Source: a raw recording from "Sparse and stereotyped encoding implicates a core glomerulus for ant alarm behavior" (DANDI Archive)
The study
The authors image odour-evoked calcium responses in the antennal lobe, the brain's first smell centre, of living clonal raider ants (Ooceraea biroi). They ask how alarm pheromones are represented across its glomeruli and how alike this is between individuals. Ants were given alarm pheromones, general odorants or paraffin oil (negative control).

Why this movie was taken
It is one of many recordings, from the unilateral alarm pheromone set, and was not chosen for what it shows. A worker 97-104 days into adulthood (ObirOrco-QF2, 15xQUAS-GCaMP6s, ie1-DsRed) received the alarm pheromone 4-methyl-3-heptanol (48%) from 2.3 to 7.3 s. GCaMP6s in olfactory sensory neuron axons brightens as calcium rises. Right antennal lobe, two-photon; up is lateral, right is anterior, though the picture may be rotated or mirrored. Left panel: fluorescence, dim planes brightened. Right panel: largest dF/F among planes against the first two volumes, black 0% or less, white +150%; falls are not shown. Maximum projection of 8 of 33 planes (35-140 µm deep, 15 µm apart), so depth is lost. 40 volumes, about 1.2 s apart, 0-47.18 s; 0.385 µm per pixel. Sideways movement was corrected; depth drift was not and can cause speckle, patches or bright edges at right.

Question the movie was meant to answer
Does calcium change in the antennal lobe around the odour pulse, and if so where, when and for how long?

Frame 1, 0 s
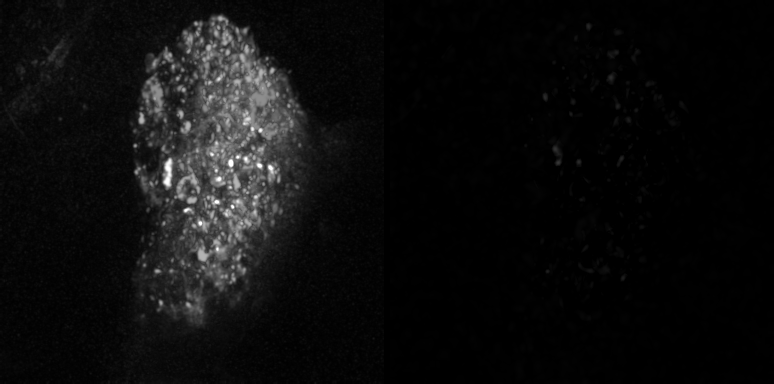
The antennal lobe is at rest, about two seconds before the odour arrives. Olfactory sensory neurons in the antenna send axons here through the antennal nerve. In insects generally, neurons sharing an odorant receptor converge on the same glomerulus, where they synapse onto projection neurons and local interneurons. Clonal raider ants have about 500 glomeruli, an expansion thought to support chemical communication.

GCaMP6s is driven from Orco, the co-receptor that odorant receptors need, so the labelled lobe is a dense mass of sensory axons and terminals; the signal is therefore the input to the lobe, not its output. When an odorant opens the receptor channels, spikes should travel down the axons and open calcium channels at the terminals, triggering transmitter release. The pulse of 4-methyl-3-heptanol will test which glomeruli receive that drive, and how long calcium stays raised, though GCaMP6s decays slowly and stretches brief events.

The terminals already glow, with scattered very bright puncta among dimmer neuropil. These may be axon swellings rich in indicator or resting calcium; brightness alone does not mean activity. The dF/F map is nearly empty, as it must be since this volume helps set the baseline. Its faint, scattered specks probably reflect noise or slight movement rather than glomerular responses.

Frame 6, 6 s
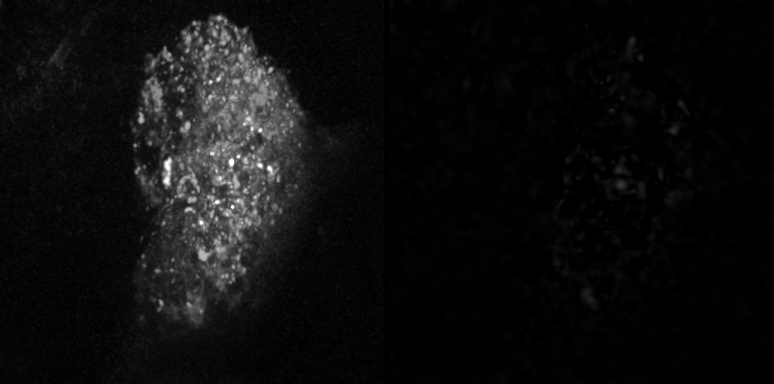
About 3.7 s into the pulse, the sensory terminals show no clear calcium rise. GCaMP6s responds within a few hundred milliseconds, so strong, widespread receptor drive at the antenna should already have brightened many glomeruli; the lobe's fluorescence is instead flat or slightly lower. This does not yet mean the odour fails to act: in a study of this species with much the same protocol, the first five volumes, about up to now, served as baseline because responses were rarely seen earlier (PMC11265976).

The faint signals present do not behave like odour-driven input. A small patch in the central neuropil and specks across the lobe appear together at 2 s, in the first volume outside the baseline, and the patch does not build as odour continues. Diffuse signal in the broad upper part peaks near 4 s and has mostly gone by 6 s while odour is still on; with the curved streak at the lobe's edge, it fits slight depth drift better than receptor drive. A second weak patch toward the narrow end is steady since 4 s and too weak to interpret.

Input may be sparse or the odour may arrive late, and some responding glomeruli may lie between the displayed planes.

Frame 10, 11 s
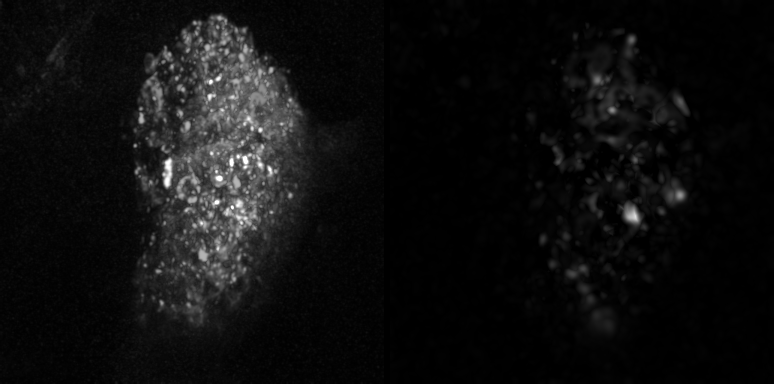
Alarm pheromone input now reaches a few glomeruli, and calcium rises in three separate groups of sensory terminals. A paired patch at the lobe's edge strengthens by 7 s, as the pulse ends. A broad, dim glow about 17 µm across at the far narrow end rises from 7 to 8 s. A compact patch about 10 µm across, plausibly one glomerulus, appears in the central neuropil at 8 s, climbs steeply by 10 s and stands roughly 75% above baseline at 11 s, nearly 4 s after the odour ended.

The same three places light up at almost the same times in another recording of this ant given the same pheromone, which drift would hardly reproduce, so these are very probably odour responses. So few glomeruli fit the sparse coding of alarm pheromones reported in this species (PMC11265976). The delay probably combines odour delivery and the slow build-up of odour at the receptors; the responses outlast the pulse either because odour lingers or because the neurons keep firing.

At 11 s, speckle and swirls also spread through the upper lobe while puncta change across it. Those are absent from the other recording, so depth drift probably accounts for them, as for the weak chain of patches above the narrow-end glow.

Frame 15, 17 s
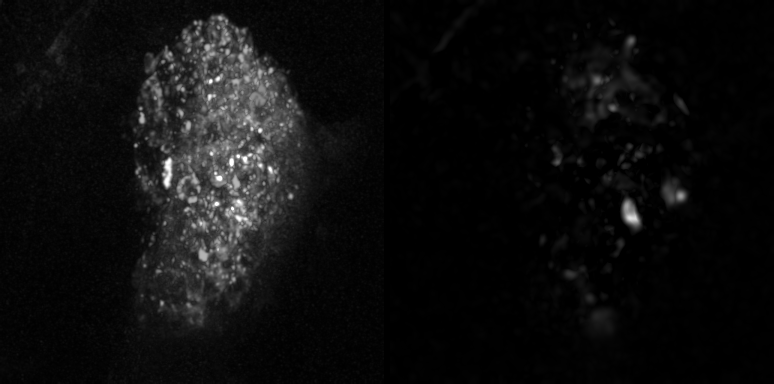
The three odour-driven terminal groups hold their calcium high long after the pulse, with little recovery by 17 s, almost 10 s after odour ended. The central patch reaches its peak, about 80% above baseline, near 16 s. The paired patch at the lobe's edge stays nearly steady, and the dim narrow-end glow peaks near 13 s and slips only slightly.

GCaMP6s usually decays over a second or a few, so the indicator alone cannot hold a signal this long. Odour clinging to the antenna or prolonged firing of the receptor neurons could sustain it. Another recording of this ant with the same pheromone shows the same slow plateau at all three sites, so persistence belongs to the response and need not mean drift.

The central patch also lengthens to roughly 13 µm between 13 and 16 s. A streak along a fibre-like structure outside the lobe emerges at 15 s together with that lengthening, so a small shift in depth probably exposes more of the active glomerulus. Speckle across the lobe meanwhile fades after 13 s, unlike the three responding groups.

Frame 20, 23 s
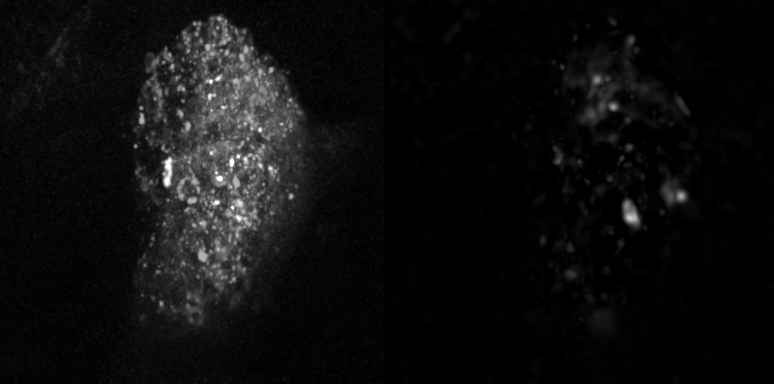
The odour-driven calcium begins a slow decline, almost 16 s after the odour ended. The central patch falls from its peak near 80% to about 65% above baseline, and the narrow-end glow has lost around two fifths of its peak. A fall this gradual is too slow for the indicator alone, so receptor firing is probably tapering as odour clears from the antenna. The compact half of the paired edge patch runs later: it peaks near 21 s, then dips by 23 s.

Depth movement still modulates the picture. The central patch is shorter at 19 to 22 s and longer again at 23 s, and the fibre-like streak outside the lobe disappears and returns with it. The wobble in length is therefore probably tissue movement laid over a real response, not glomerular tissue switching on and off.

Two small spots in the upper lobe are also strong from 18 s. They wax and wane with the streak at the lobe's edge, the curved patch opposite and the general speckle, so they look like displaced tissue and not receptor-driven input.

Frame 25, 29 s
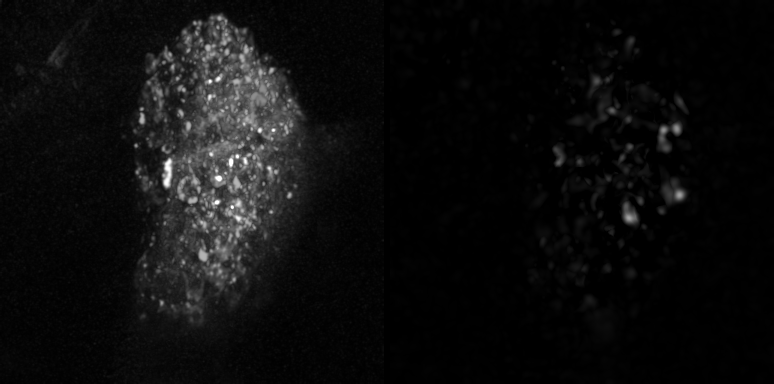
The odour response is recovering: calcium in the central patch falls by more than a third from 23 s and at 29 s is about half its peak, while the narrow-end glow is down to about a third. The decline is smooth and shared by both, which fits receptor neurons gradually ceasing to fire. The diffuse half of the paired edge patch also dims, but its compact half changes little, so its terminals may be driven for longer.

Meanwhile a new group of terminals brightens abruptly near the lobe's edge, about 21 s after the odour ended. Two or three adjoining spots spanning roughly 13 µm are barely hinted at by 28 s and stand out at 29 s, with matching puncta in the raw fluorescence. This delay makes direct odour drive unlikely. The neuropil around it does not change unusually in that step, which favours a local, spontaneous burst in a few receptor neurons, though a small depth shift remains a rival.

A curved patch on the opposite edge strengthens at 25 s and weakens by 29 s, and diffuse upper-lobe signal waxes and wanes with it; tissue motion probably contributes to both.

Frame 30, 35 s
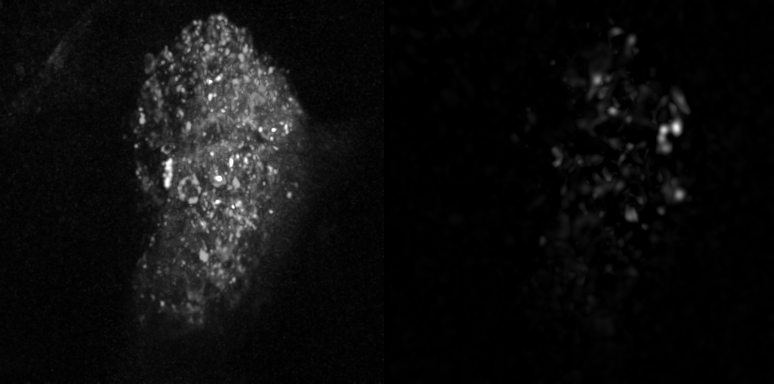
The edge group of sensory terminals that appeared at 29 s neither fades nor moves: it holds at 30 s, brightens from 31 s and is the strongest signal in the lobe by 35 s, with its puncta also bright in the raw fluorescence. A single brief burst should be declining by now, so either the neurons keep firing, as the odour-driven ones appeared to, or terminals have been carried into an imaged plane. At 31 s the streak beside the group, an upper-lobe spot and the speckle strengthen with it, so movement probably adds to its brightness. Its absence from two other recordings of this ant suits an occasional event of either kind.

The odour response keeps recovering underneath. The central patch shrinks and dims steadily, volume by volume, to about a third of its peak at 35 s. This smooth course differs from the abrupt changes in the moving structures and is what fading receptor input should look like. The compact half of the older paired patch declines more slowly.

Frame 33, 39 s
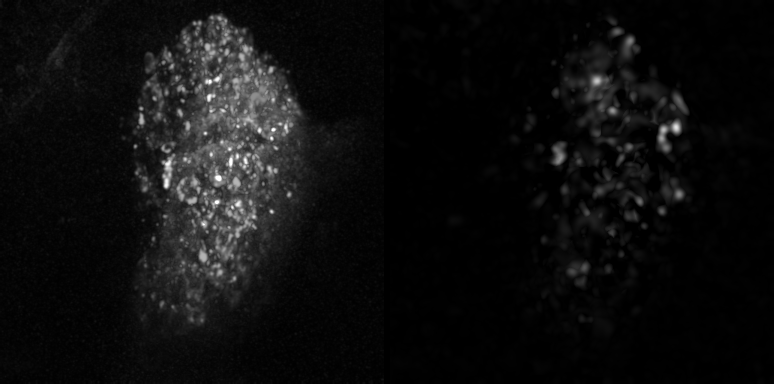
Calcium in the central odour-driven terminals has almost returned to rest. The patch is reduced to a faint spot by 38 s, and its raw fluorescence is back near its level before the odour. The response therefore rose at 8 s and recovered over about 30 s, far longer than the 5 s pulse. The compact spot of the older paired edge patch has declined only to a little over half its peak, so recovery differs between glomeruli.

Elsewhere, separate parts of the lobe change together, which fits sensory tissue shifting in depth better than renewed receptor drive. A curved patch on the edge opposite the strong group, probably the one that came and went around 25 to 29 s, grows from 36 s and is bright by 38 s. A compact patch near the narrow end emerges at 38 s, and hazy signal spreads through the upper lobe. Over the same few seconds an elongated bright body beside the curved patch dims in the raw fluorescence, as if sliding out of the imaged plane.

The strong edge group that lit up at 29 s keeps its shape and dims only modestly, as do its puncta.

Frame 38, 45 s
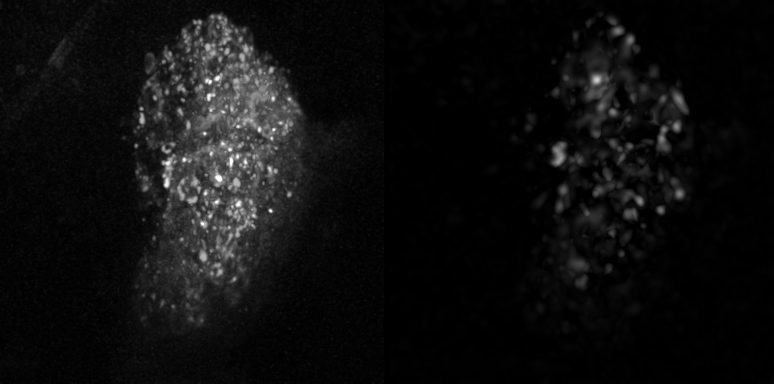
The edge group of terminals that lit up at 29 s now weakens. It dims from 40 s, mostly by 42 s, then more slowly with its shape intact, and its puncta are fainter in the raw fluorescence. A plateau of about ten seconds followed by a fall over several more is compatible with a bout of spontaneous receptor firing that has stopped. Odour drive remains unlikely, since this group appeared about 21 s after the pulse and a second trial of the same pheromone in this ant did not activate it. Movement could still contribute.

The rest of the lobe argues that tissue has indeed moved in depth. The streak beside the group persists as the group dims, small spots emerge below the curved patch and in the lower central neuropil, and the speckle is now as strong as at any time. A little signal returns at the central patch's site with this speckle, so it is more likely displaced puncta than renewed input. The curved patch, upper-lobe spot and older edge spot stay comparatively steady, the last still well above its starting level.

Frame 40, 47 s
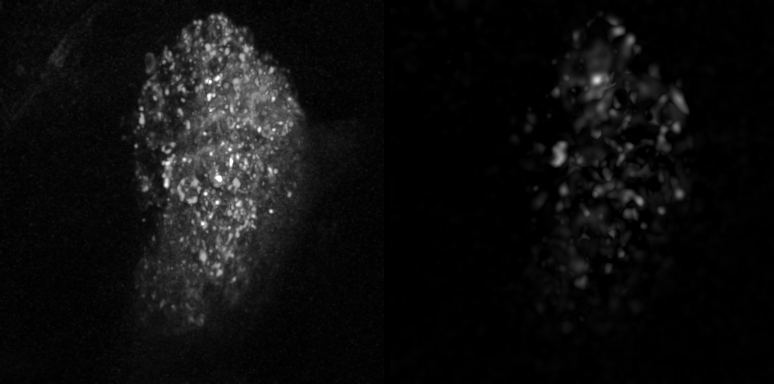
The sensory terminals settle into a nearly constant pattern as the recording ends, almost 40 s after the odour stopped. The dim narrow-end glow has returned almost to baseline, and the central patch site carries only weak signal. The compact spot of the edge pair is lower than at 45 s and a little under half its peak, so that glomerulus has still not fully recovered. The group that appeared at 29 s weakens slightly further while the streak beside it does not, which fits calcium decay somewhat better than a shared shift.

The curved edge patch and the upper-lobe spot remain bright with little change. Signals this stable, so long after the pulse, probably reflect tissue now sitting at a different depth than in the two baseline volumes: bright axon swellings compared with dimmer tissue would read as lasting calcium.

Across the movie, 4-methyl-3-heptanol evokes a sparse response in three places: the central patch, the paired edge patch and the narrow-end glow. All rise as the pulse ends and decline over tens of seconds. Other weak responses, or ones in the planes not shown, could have been missed.

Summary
Olfactory sensory neurons carry odour signals from the antenna into the antennal lobe, where, in insects generally, neurons sharing a receptor converge on one glomerulus. GCaMP6s here reports calcium in their terminals, the lobe's input.

At rest (0 s) the terminals glow as puncta among dimmer neuropil. 4-methyl-3-heptanol (2.3 to 7.3 s) evokes no widespread rise, but a sparse one. A paired patch at the lobe's edge strengthens by 7 s, a dim glow at the narrow end follows, and a compact central patch, about 10 µm across, appears at 8 s and is bright at 11 s. The central patch peaks around 16 s, about 80% above baseline, falls to half by 28 to 29 s and is nearly back to rest at 38 s. The glow fades on a similar course; the edge pair declines more slowly.

Another edge group appears abruptly at 29 s, strengthens to 35 s and dims after 40 s; it may be spontaneous firing or movement. A curved patch on the opposite edge and an upper-lobe spot, bright from 38 to 47 s, vary together with speckle across the lobe, so tissue moving in depth probably explains them.

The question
Yes: calcium changes around the pulse, in a few places. The central patch, the edge pair and the narrow-end glow rise between 7 and 10 s, as the odour ends, and outlast it by about 20 to 40 s. Drift alone is unlikely, because the same three sites rise and decline with nearly the same timing in a second recording of this ant given this pheromone, in which the upper lobe stays quiet. Such sparseness agrees with other work in this species (PMC11265976). Exact sizes and durations are less certain, because depth shifts alter the central patch's length and the late signal at its site. The group at 29 s and the other late patches come too late, and do not recur, so they are unlikely to be odour responses. Weak input, or responses in undisplayed planes, could have been missed.

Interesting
1. The three sites may differ in tuning. In a recording of the same ant given 4-methyl-3-heptanone, the central patch brightens strongly by 6 s, but the edge pair and narrow-end glow do not. This suits a broadly tuned glomerulus beside alcohol-selective ones, as reported for the "panic" glomeruli PGb and PGa (PMC11265976). Which site is which is a guess; matching glomeruli in single planes and repeating both odours would test it.

2. The responses last far longer than the pulse and than GCaMP6s decay. Lingering odour or prolonged receptor firing could explain this; confidence in either is low. Measuring odour at the antenna, or recording sensilla electrically, would separate them.

3. The elongated bright body near the lobe's edge, about 12 µm long, is solid at 29 s but dimmer and beaded at 39 and 47 s, while the curved patch beside it brightens. One structure tilting or sliding through the imaged plane is likely; bleaching, axon swelling or calcium change is less so. Closely spaced planes and a calcium-insensitive label in the same axons would test this.

4. A ring of labelled material about 10 µm across keeps its place in the central lobe from 0 to 47 s. It could be a glomerulus with sensory terminals around its rim and a core occupied by other neurites, or axons encircling a cell or trachea. Confidence is low to moderate. Finer optical sections with synaptic and nuclear stains would distinguish these.

